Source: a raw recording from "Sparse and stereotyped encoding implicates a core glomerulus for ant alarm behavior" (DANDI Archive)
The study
The authors image odour-evoked calcium responses across the antennal lobe, the brain's first smell centre, in living clonal raider ants (Ooceraea biroi). They ask how alarm pheromones are represented across glomeruli and how alike this is between individuals. Ants received one alarm pheromone, general odorant or paraffin oil control per recording.

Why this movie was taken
It is one recording of many, from the general odorant set, not chosen for what it shows. A 60-day-old worker (ObirOrco-QF2, 15xQUAS-GCaMP6s, ie1-DsRed) received 48% propionic acid from 2.3 to 7.3 s. GCaMP6s in olfactory sensory neuron axons brightens as calcium rises. Right antennal lobe; up is lateral, right is anterior, though the picture may be rotated or mirrored. Left panel: fluorescence, dim planes brightened. Right panel: largest dF/F among planes against the first two volumes, black 0% or less to white +156%; falls are not shown, and movement or depth drift can cause speckle, patches or bright edges. Two-photon maximum projection of 8 of 33 planes, 15 µm apart, 35-140 µm deep; sideways movement corrected per plane, bleaching not corrected. 40 volumes, about 1.2 s apart, 0 to 47.18 s; 0.385 µm per pixel.

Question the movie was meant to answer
Does fluorescence in the antennal lobe change around the propionic acid stimulus, and if so where, when and for how long?

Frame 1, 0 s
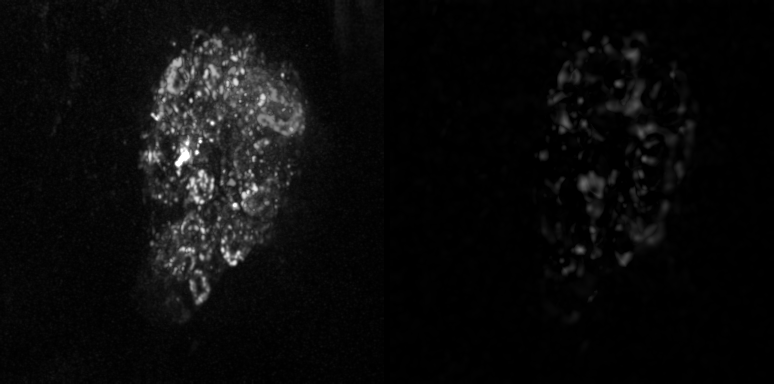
The antennal lobe is at rest, about two seconds before propionic acid arrives, and its sensory axons already carry enough baseline GCaMP6s fluorescence to outline part of the glomerular map. Olfactory sensory neurons run from the antenna into the lobe, where, in insects generally, axons sharing a receptor converge on one or a few glomeruli and synapse onto projection neurons and local interneurons. Clonal raider ants have roughly 500 glomeruli. Several appear here as rings or curled bands with darker cores, as expected if sensory terminals crowd the glomerular rim, as in other Hymenoptera. The scattered bright grains are probably axonal varicosities, or in some cases indicator aggregates; brightness here reflects expression as well as calcium.

When odorant opens receptor channels, spikes should reach the terminals, calcium should enter and GCaMP6s should brighten, so the active glomeruli identify the input channels. The reporter follows Orco-expressing neurons, whereas in flies many acids are sensed by ionotropic receptors without Orco, so a weak or sparse response is possible.

The faint dF/F patches are only the first volume's departure from a baseline that includes it. They precede the odour, so they reflect spontaneous fluctuation, noise or slight movement, and set the level a response must exceed.

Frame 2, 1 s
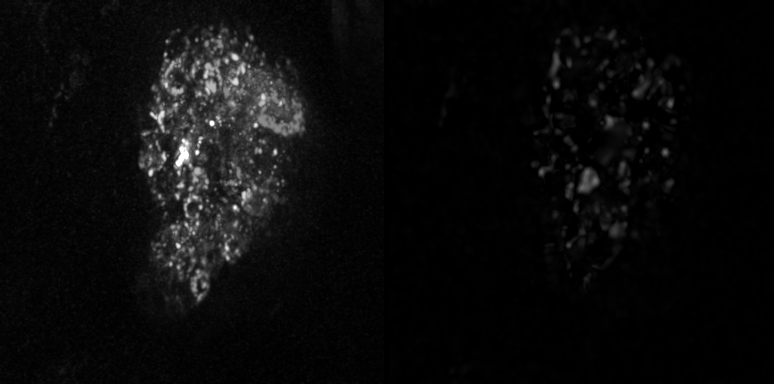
The antennal lobe is still unstimulated, and what changed is most likely which depth of each glomerulus is being sampled, not how active its axons are. Near the middle of the lobe, a beaded ring of terminals gives way to a compact patch with a small ring beside it. At one edge, a branched stretch, probably axon, comes into view, while the large curved glomerulus near the opposite edge keeps its place with a fuller band. Gains and losses of whole outlines side by side fit the brain shifting a few micrometres in depth, perhaps from haemolymph pulsation or gut and head muscles. Calcium entry should brighten a glomerulus without redrawing it, though spontaneous firing could still add to some patches.

dF/F remains weak and scattered apart from one patch at the middle glomerulus, about 30% above baseline in both pre-odour volumes. Because the two baseline volumes sample different depths, their average matches neither, so about 30% there is the level an odour response must exceed. A convincing one should keep its glomerular shape and last several volumes.

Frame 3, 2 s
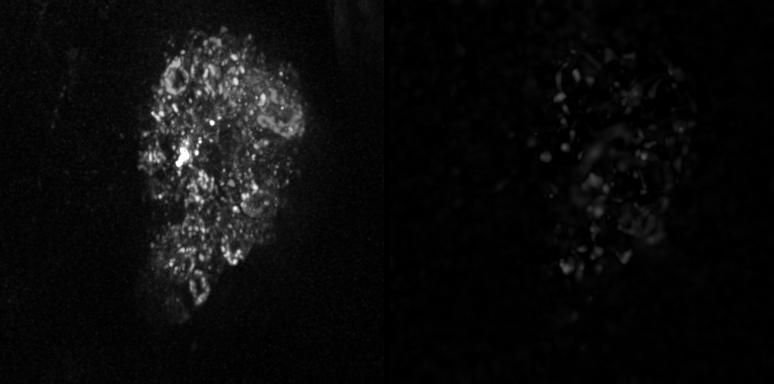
Propionic acid delivery has only just begun, and the sensory axons show no clear calcium response yet. This third volume starts at about 2.4 s, roughly 0.1 s after nominal onset. Odour must still reach the antenna, spikes must travel to the lobe and GCaMP6s must rise, so a silent or barely started response is expected.

The lobe has almost returned to the depth it had at 0 s. The ring at one edge closes around its dark core again, the cup of terminals near the opposite border is back, and the large curved glomerulus shows its folded band. Near the middle, the small ring is lost and the beaded cluster returns, while the branched stretch shrinks. Such a near-complete reversal strengthens the case for the brain moving back and forth in depth, and means the second baseline volume was the displaced one.

dF/F stays faint and scattered, even in this first volume outside the baseline. A weak rounded outline resembles a glomerulus, but is no stronger than earlier fluctuations, so only persistence would make it a candidate response.

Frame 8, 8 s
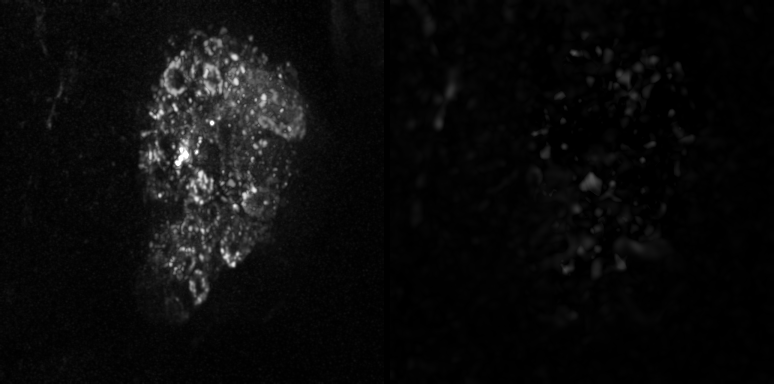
Propionic acid delivery has ended without a clear calcium rise in the Orco axons so far. This volume starts about 1 s after nominal offset. dF/F stays weak and granular, changing place from volume to volume, and the rounded outline flagged at 2 s only flickers. One compact patch near the middle of the lobe persists, but at 20 to 30% it is no stronger than before the odour, so it reflects the mismatched baseline depths rather than a response.

The large curved glomerulus has begun to dim, by about 10% against 4% for the rest of the lobe, while its folded outline stays in place. Reduced resting activity could cause this, as could slow tilt; falls do not appear in dF/F.

A thin process outside the lobe has gained signal since 4 s, probably by moving into a sampled plane. In another recording from this ant, isopropanol produced a broad rise by about 4 s, so reporter and preparation can respond promptly. Propionic acid probably reaches few Orco channels; published work on 60-day-old workers found some, including one alarm-sensitive glomerulus (PMC11265976). A late response remains possible.

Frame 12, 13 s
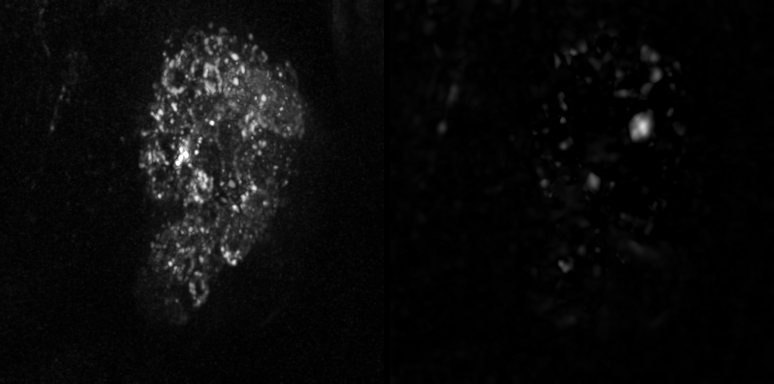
A glomerulus at the inner border of the large curved one has brightened strongly, and this is the best candidate so far for a delayed response in Orco axons. Its dF/F rises from near zero at 8 s to about 14% at 10 s, 59% at 11 s and 88% at 13 s. Beaded terminals light up there while the rest of the lobe stays almost unchanged between 10 and 11 s, so a displacement of the whole brain is unlikely. In two other ants given propionic acid, a glomerulus in a similar place brightened on a similar slow course, from about 6 to 9 s. Slow odour build-up, an off-response or lingering acid could set the delay; fly sensory axons also show off and prolonged calcium responses (PMC5960692). Spontaneous firing or local tissue movement remains possible.

The large curved glomerulus has meanwhile dimmed by about 30%, against 10% for the rest of the lobe. Its band fades largely in place, so suppressed resting activity is plausible, as odours can inhibit fly sensory neurons (PMC5676773), though a local tilt is not excluded.

The middle patch stays near 30%, its level before the odour, so it shows no response.

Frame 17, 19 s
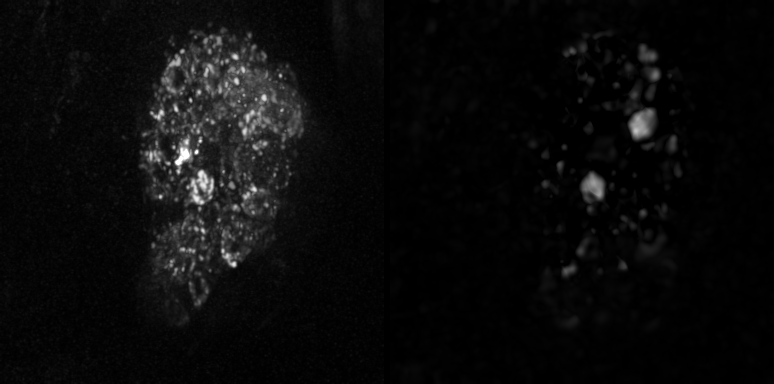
The middle glomerulus now joins the one beside the large curved glomerulus, and a calcium rise probably underlies both while brain movement makes them flicker. The middle patch goes from about 29% at 15 s to 54% at 16 s, drops to 27% at 17 s, then reaches 74% by 19 s. Its folded outline was already visible at 0 s and returns much brighter rather than redrawn, which favours calcium entry. The dip at 17 s coincides with a shift in depth: the patch beside the curved glomerulus narrows too, and the ring near the lobe's lateral edge is crisp then but softened at 18 to 19 s. Synchronised firing should not redraw that ring.

The patch beside the curved glomerulus peaks near 98% at 16 s and stays above 80% in both depth states. No clear decay about 12 s after nominal offset would require lingering odour, continued firing or slow calcium clearance. The curved glomerulus remains dimmer than before the odour. Most of the lobe is weak and scattered, so any response is confined to few glomeruli.

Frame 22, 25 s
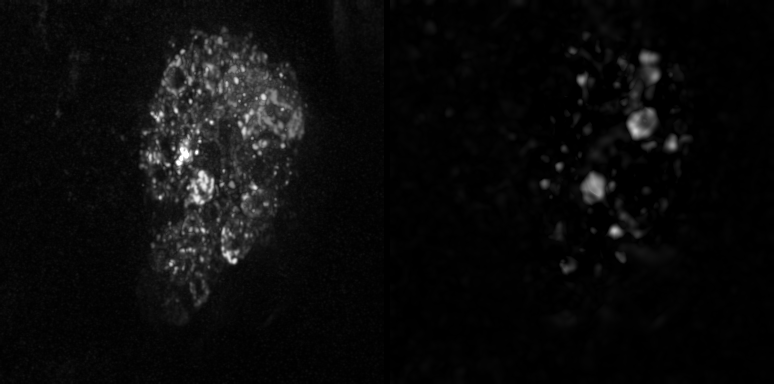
Two glomeruli have settled into a slowly sagging plateau while the lobe stays fairly still, which fits prolonged calcium elevation better than a lasting displacement. By 25 s, about 18 s after nominal offset, the middle patch is near 80% and the one beside the large curved glomerulus has eased from its 98% peak to about 75%. The rest of the anatomy stays closely matched across these volumes. Terminals that stopped firing should clear calcium well within this time, so lingering acid, sustained firing or slow clearance is needed; in another ant given propionic acid, the glomerulus in the similar place also stayed high for many seconds. Tonic activity unrelated to odour remains possible.

The patch beside the curved glomerulus still narrows at 22 s and refills at 23 s, so small depth changes continue. By 25 s it has a brighter rim around a dimmer core, as expected for terminals crowding a glomerular shell. The curved glomerulus has recovered most of its brightness and its folded band, as if a transient suppression were lifting.

Two smaller spots, one beside the curved glomerulus and one below the middle patch, become firmer from about 22 s; movement or activity could produce them.

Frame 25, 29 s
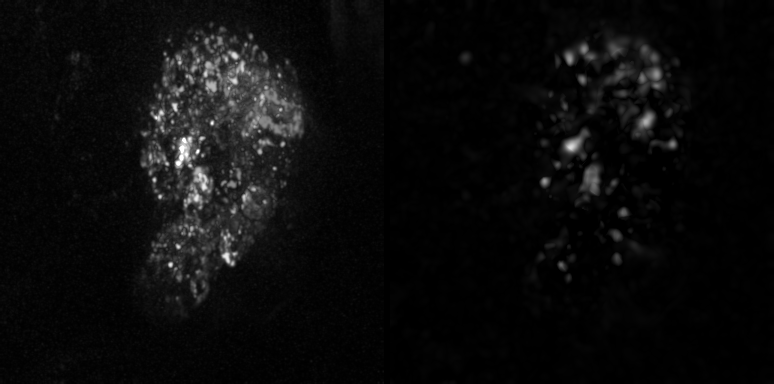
The lobe probably shifted or tilted abruptly between 28 and 29 s, so most of the new dF/F reflects which terminals are being sampled rather than fresh odour-driven activity. Through 28 s the two glomeruli held their plateau, the one beside the large curved glomerulus merely losing its dim core. Then, within one volume, that patch shrank to an irregular remnant, the middle patch became narrow and uneven, and a strong patch arose at the bright beaded cluster nearby, with speckle across the lateral lobe.

Anatomy changed in the same step: the ring near the lateral edge lost its open core, the middle cluster broke up, and a rounded glomerulus farther medially gained a clearer rim. Calcium clearance could dim terminals but should not redraw so many outlines together. Spontaneous firing in the new patch remains possible, but about 22 s after nominal offset it is a poor candidate for a propionic acid response. Because both plateau glomeruli were moved off their sampled position, their sudden loss says little about whether their calcium had fallen.

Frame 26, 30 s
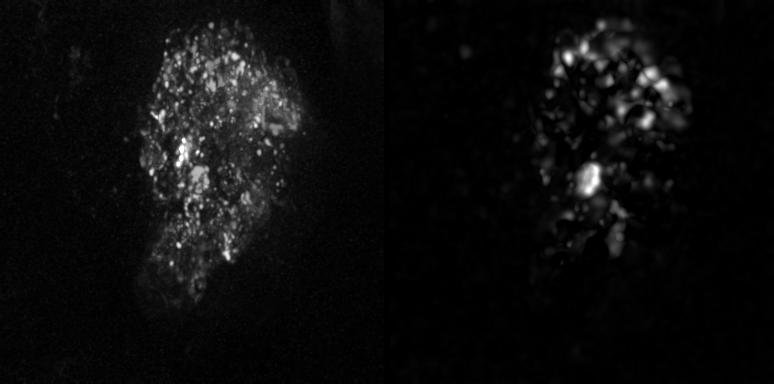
The brain has probably moved again, to a position much like the displaced baseline volume at 1 s, since glomeruli are redrawn across the lobe about 23 s after nominal odour offset. The large curved glomerulus's folded band changes shape, the rounded medial glomerulus loses its rim, and an open ring of terminals appears at the lobe edge beside the bright beaded cluster, as at 1 s.

The middle glomerulus, uneven at 29 s, now fills a solid oval with a brighter margin and gives the strongest dF/F so far. A compact patch with a small ring beside it lay there at 1 s too, but it is now about half as bright again, so raised calcium probably adds to the effect of position. The patch at the beaded cluster vanishes within one volume although those terminals stay bright, which weakens the idea of spontaneous firing there. The one beside the curved glomerulus remains small, while speckle strengthens across the lateral lobe, where displacement is the simpler cause.

The jump itself is therefore mostly movement; any calcium in the middle glomerulus more likely continues its earlier rise than starts a new propionic acid response.

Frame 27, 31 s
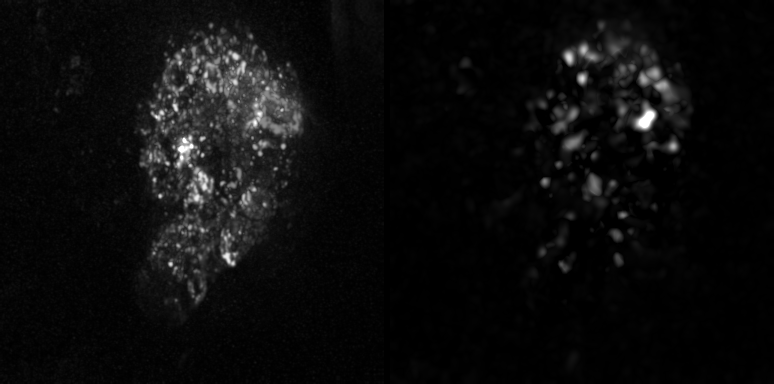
The brain has probably shifted in depth again, and the middle glomerulus's peak at 30 s collapses within one volume. Its solid oval breaks into beaded terminals and its dF/F falls to roughly half, over a smaller area. GCaMP6s could lose some signal in 1.2 s if firing stopped, but calcium clearance would not restore other glomeruli at the same time. The large curved glomerulus regains its rounded, folded band, the medial glomerulus its rim, and the ring near the lateral edge its open core.

The strongest dF/F now lies in a compact spot at the inner border of the curved glomerulus. It was already present at 30 s and intensifies as bright terminals come into view there, so a sampling change explains its jump. Calcium left from the earlier brightening of the glomerulus at this border could add to it. About 24 s after nominal offset, the sudden change itself is a poor candidate for a propionic acid response. Because position changed, the collapse does not show that calcium in the middle glomerulus fell.

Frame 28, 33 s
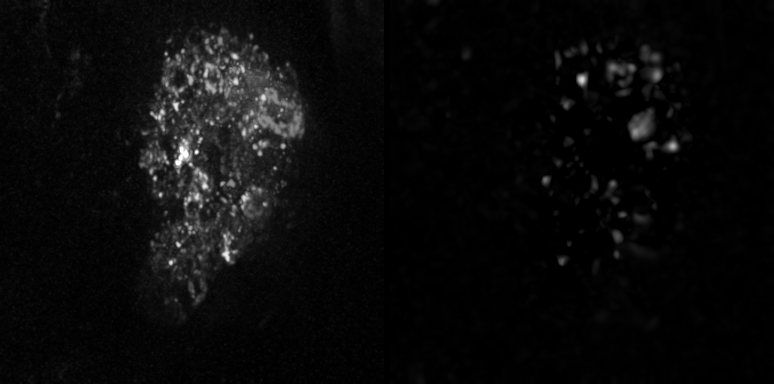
The brain has probably moved back toward its depth in the second baseline volume, because most dF/F fades just as glomerular outlines resharpen. The speckle across the lateral lobe thins out, and the middle patch nearly disappears as a small ring with a dark core opens among its terminals, as at 1 s. The large curved glomerulus regains a crisp folded band, the ring near the lateral edge stays open, and faint processes outside the lobe come back into view. Such a broad loss in one volume fits reversed displacement better than many axon populations clearing calcium together.

At the inner border of the curved glomerulus, the intense compact spot gives way to a dimmer, rounded, glomerulus-sized patch of about 57%. Its persistence while the rest of the lobe quietens suggests that calcium there is still raised, though incomplete realignment could contribute. About 25 s after nominal offset, it is more likely the tail of the rise that began near 10 s than a new event.

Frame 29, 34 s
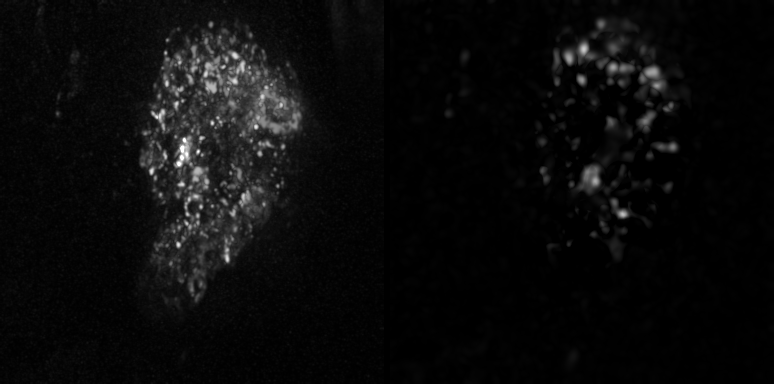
The brain has probably moved again, away from the position it held at 33 s and toward that of 30 s. The two main glomerular patches swap strength in the same step. The rounded one at the inner border of the large curved glomerulus shrinks to a narrow remnant, while the middle patch returns as its beaded terminals draw together into a compact cluster. Speckle also returns across the lateral lobe.

Anatomy changes with them: the curved glomerulus loses its crisp folded band and looks more like a ring around a bright core, the ring near the lateral edge loses its clear opening, and the medial glomerulus's outline softens. Calcium clearing from one axon population while entering another could produce the swap, but not all this redrawing. A glomerulus with raised calcium can slip out of the sampled planes, so the quick loss beside the curved glomerulus does not show that its calcium has fallen. About 27 s after nominal offset, the swap itself is no new propionic acid response.

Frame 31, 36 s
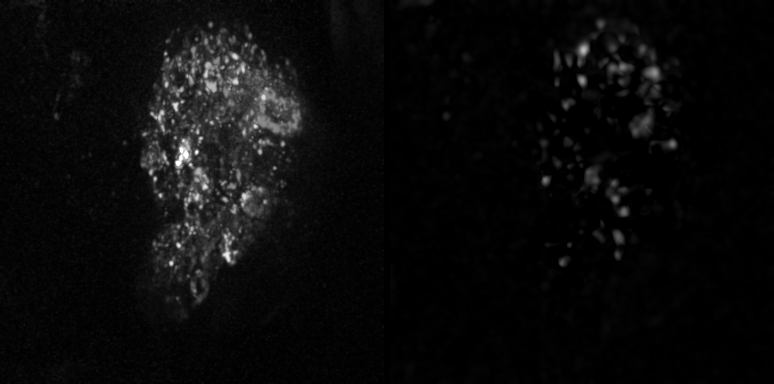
The brain is probably rocking through the same depths again, since the glomerulus at the inner border of the large curved one repeats its earlier sequence. Its narrow remnant became an intense compact spot at 35 s, then a dimmer, rounded, glomerulus-sized patch at 36 s, much as at 30 to 33 s. Meanwhile the curved glomerulus regains its folded band, the medial one its rounded rim, and lateral speckle thins. A repeat tied to anatomy fits recurring body movement, such as gut or haemolymph pumping, better than chance spontaneous bursts. The match is imperfect: the middle patch holds at 35 s and only fades at 36 s, whereas it had already halved by 31 s.

The rounded patch offers a fair comparison, because the anatomy at 36 s closely matches that at 33 s. In that position the glomerulus has dimmed from about 57% to 30%. This fits a slow fall in calcium there, about 29 s after nominal offset, though smaller depth differences could contribute.

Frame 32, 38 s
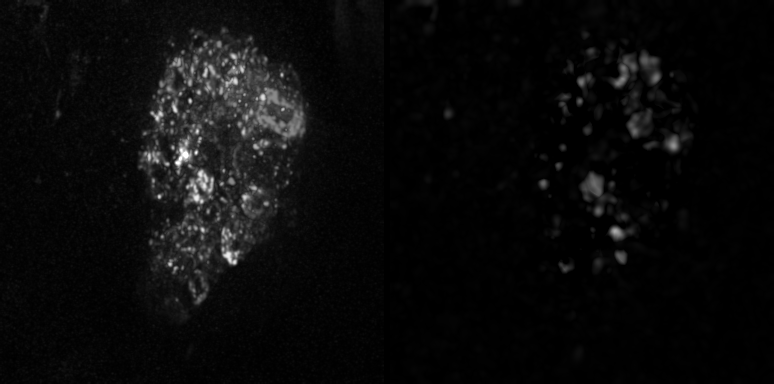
The brain has probably returned to a position much like that of the earlier plateau, because the middle glomerulus and the one at the inner border of the large curved glomerulus stand out together again. The middle patch regrows to a whole glomerulus as its scattered terminals gather into a bright beaded cluster. The other shows a slightly brighter rim around a dimmer core, as at 25 s. Both are weaker than they were in the plateau: about 50% against 80% for the middle one, and 32% against 75% for the other. With anatomy roughly matched, this points to calcium declining in both over the past 10 s.

Other outlines are redrawn on the way: the curved glomerulus's folded band becomes fuller and crisper, and the beaded cluster at the lobe edge opens into a loop. In the lateral lobe, fine speckle merges into a rounded patch and a curved band, probably other glomeruli entering the sampled planes.

The two main patches do not simply alternate, so tilt or uneven displacement fits better than the fixed rocking sequence I suggested at 36 s. About 30 s after nominal offset, their return is movement revealing a fading signal rather than a new response.

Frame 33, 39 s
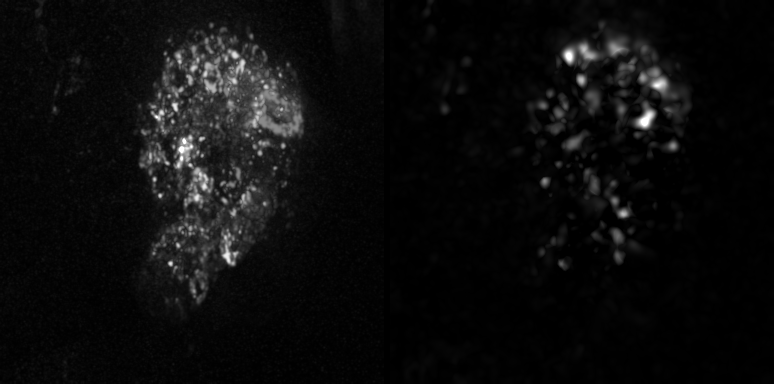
The brain has probably lurched back to the position it held at 31 s, since lateral glomeruli, the curved glomerulus and the medial one are all redrawn within one volume and now resemble that earlier state. Strong dF/F lines the lateral margin of the lobe, where terminals moving into places that were dim at baseline would give just such a rim. Small ring-like glomeruli come into view there, while the rounded patch and curved band seen at 38 s break into speckle. The curved glomerulus loses its crisp folded band, the medial one its rim, and a faint process outside the lobe reappears.

The middle glomerulus falls to a dim, narrow remnant, while the patch at the curved glomerulus's inner border contracts into an intense spot. Similar spots arose at 31 and 35 s in closely matching anatomy, which ties them to recurrent movement, perhaps muscle-driven. Local firing could add to that spot, but about 32 s after nominal offset, a widespread propionic acid response is unlikely.

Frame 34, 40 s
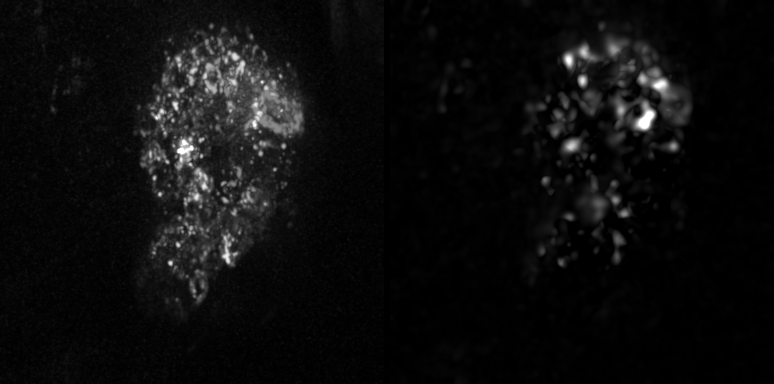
Two glomerulus-sized regions brighten smoothly while the lobe mostly holds its new position, a pattern closer to calcium entry than the earlier wholesale redrawing. A broad, weak dF/F glow now covers much of the large curved glomerulus, and a rounded one appears just medial to the middle patch's dim remnant. The spots along the lateral margin stay in place, so another lurch like the one at 39 s is unlikely.

A smaller depth shift could still explain both. The curved glomerulus's interior fills in and its dark core becomes less distinct, and diffuse light from terminals just outside the sampled planes would also look smooth. The intense spot at its inner border spreads partly around a dark core, and the bright beaded cluster strengthens as its terminals look more compact.

If calcium contributes, spontaneous firing is the likelier source: about 33 s after nominal offset, a propionic acid response is improbable. Persistence without further redrawing would strengthen the calcium reading.

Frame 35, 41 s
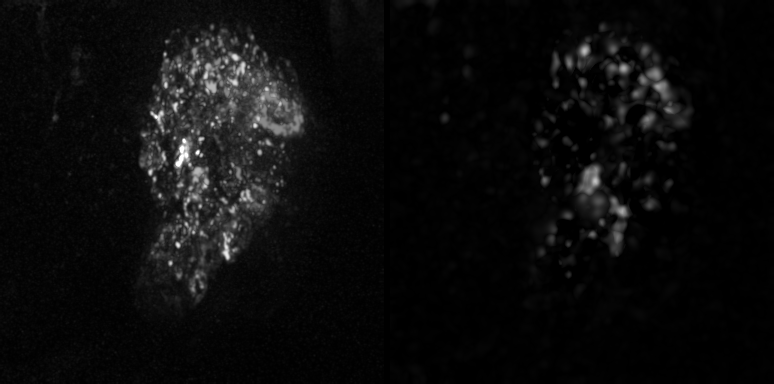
The brain has probably shifted depth again, so the calcium reading raised at 40 s fails its test for the large curved glomerulus. Its broad glow breaks into patches as its filled interior gives way to a clear rim around a dark core, and the intense spot at its inner border falls to a modest patch. The bright beaded cluster stretches into a narrower group and loses its dF/F although its terminals stay bright, as displacement would produce. Laterally, the small ring-like glomerulus loses its open outline and the marginal spots weaken.

The middle glomerulus regrows to an oval in the same volume, repeating its earlier returns. The rounded glow just medial to it persists at similar strength, so weak calcium elevation there remains possible, but terminals lying just out of focus could look the same. About 34 s after nominal offset, neither is convincing evidence for a propionic acid response.

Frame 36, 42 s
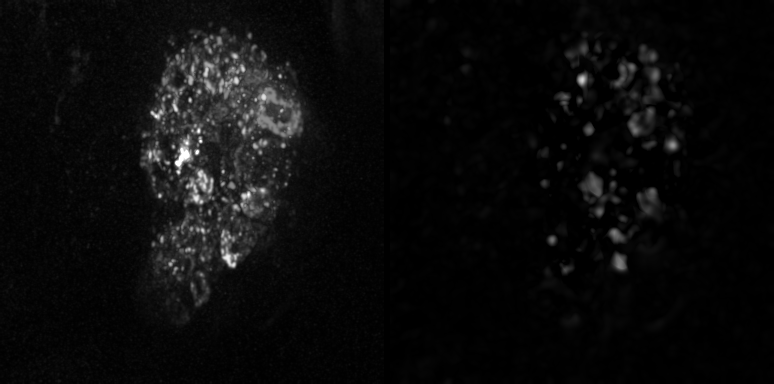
The brain has probably shifted back to the plateau position, and the rounded glow just medial to the middle glomerulus, the last part of the 40 s calcium reading, is gone within one volume. GCaMP6s could lose some signal that quickly, but the anatomy is redrawn in the same step. The large curved glomerulus sharpens into a folded band around an open core, scattered terminals in the middle glomerulus gather into a beaded cluster, and terminals at the medial lobe edge form a bright curved rim. This favours out-of-focus terminals as the glow's source.

dF/F moves with these outlines. The patch at the curved glomerulus's inner border widens again to glomerulus size, with a brighter rim around a dimmer core as at 25 and 38 s. A similar-sized patch appears over another glomerulus as its terminals become fuller, while the lateral band of patches thins. In roughly the same position as the plateau, the border and middle glomeruli now reach only about 32% and 42%, roughly half their level at 25 s. A slow calcium decline fits this better than displacement alone; about 35 s after nominal offset, nothing indicates a new response.

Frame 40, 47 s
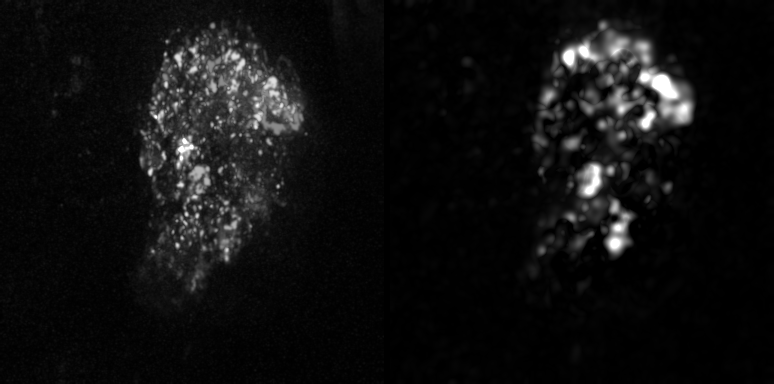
The brain probably lurched again in the last volume, after the calmest stretch for some time. From 42 to 46 s most of the lobe keeps its outlines, including the large curved glomerulus's folded band, and dF/F stays weak. The patch at that glomerulus's inner border falls from about 32% to 17%, and the middle patch is back near its pre-odour level of 30%. With the brain steadier and close to its plateau position, the two glomeruli that had brightened appear to have lost most of their raised calcium.

At 47 s dF/F surges along the lateral margin, over the curved glomerulus, in the middle glomerulus and at the medial lobe edge. The folded band breaks into grains, several medial outlines disappear, and an open ring appears beside the bright beaded cluster, as at 30 s. The lateral rim recalls 39 s, so recurring body movement, perhaps every 8 to 9 s, is plausible.

A broad spontaneous burst could add to it but would not redraw anatomy, so about 40 s after nominal offset this surge is no propionic acid response. The better candidates remain the slow, fading rises in two glomeruli after the odour.

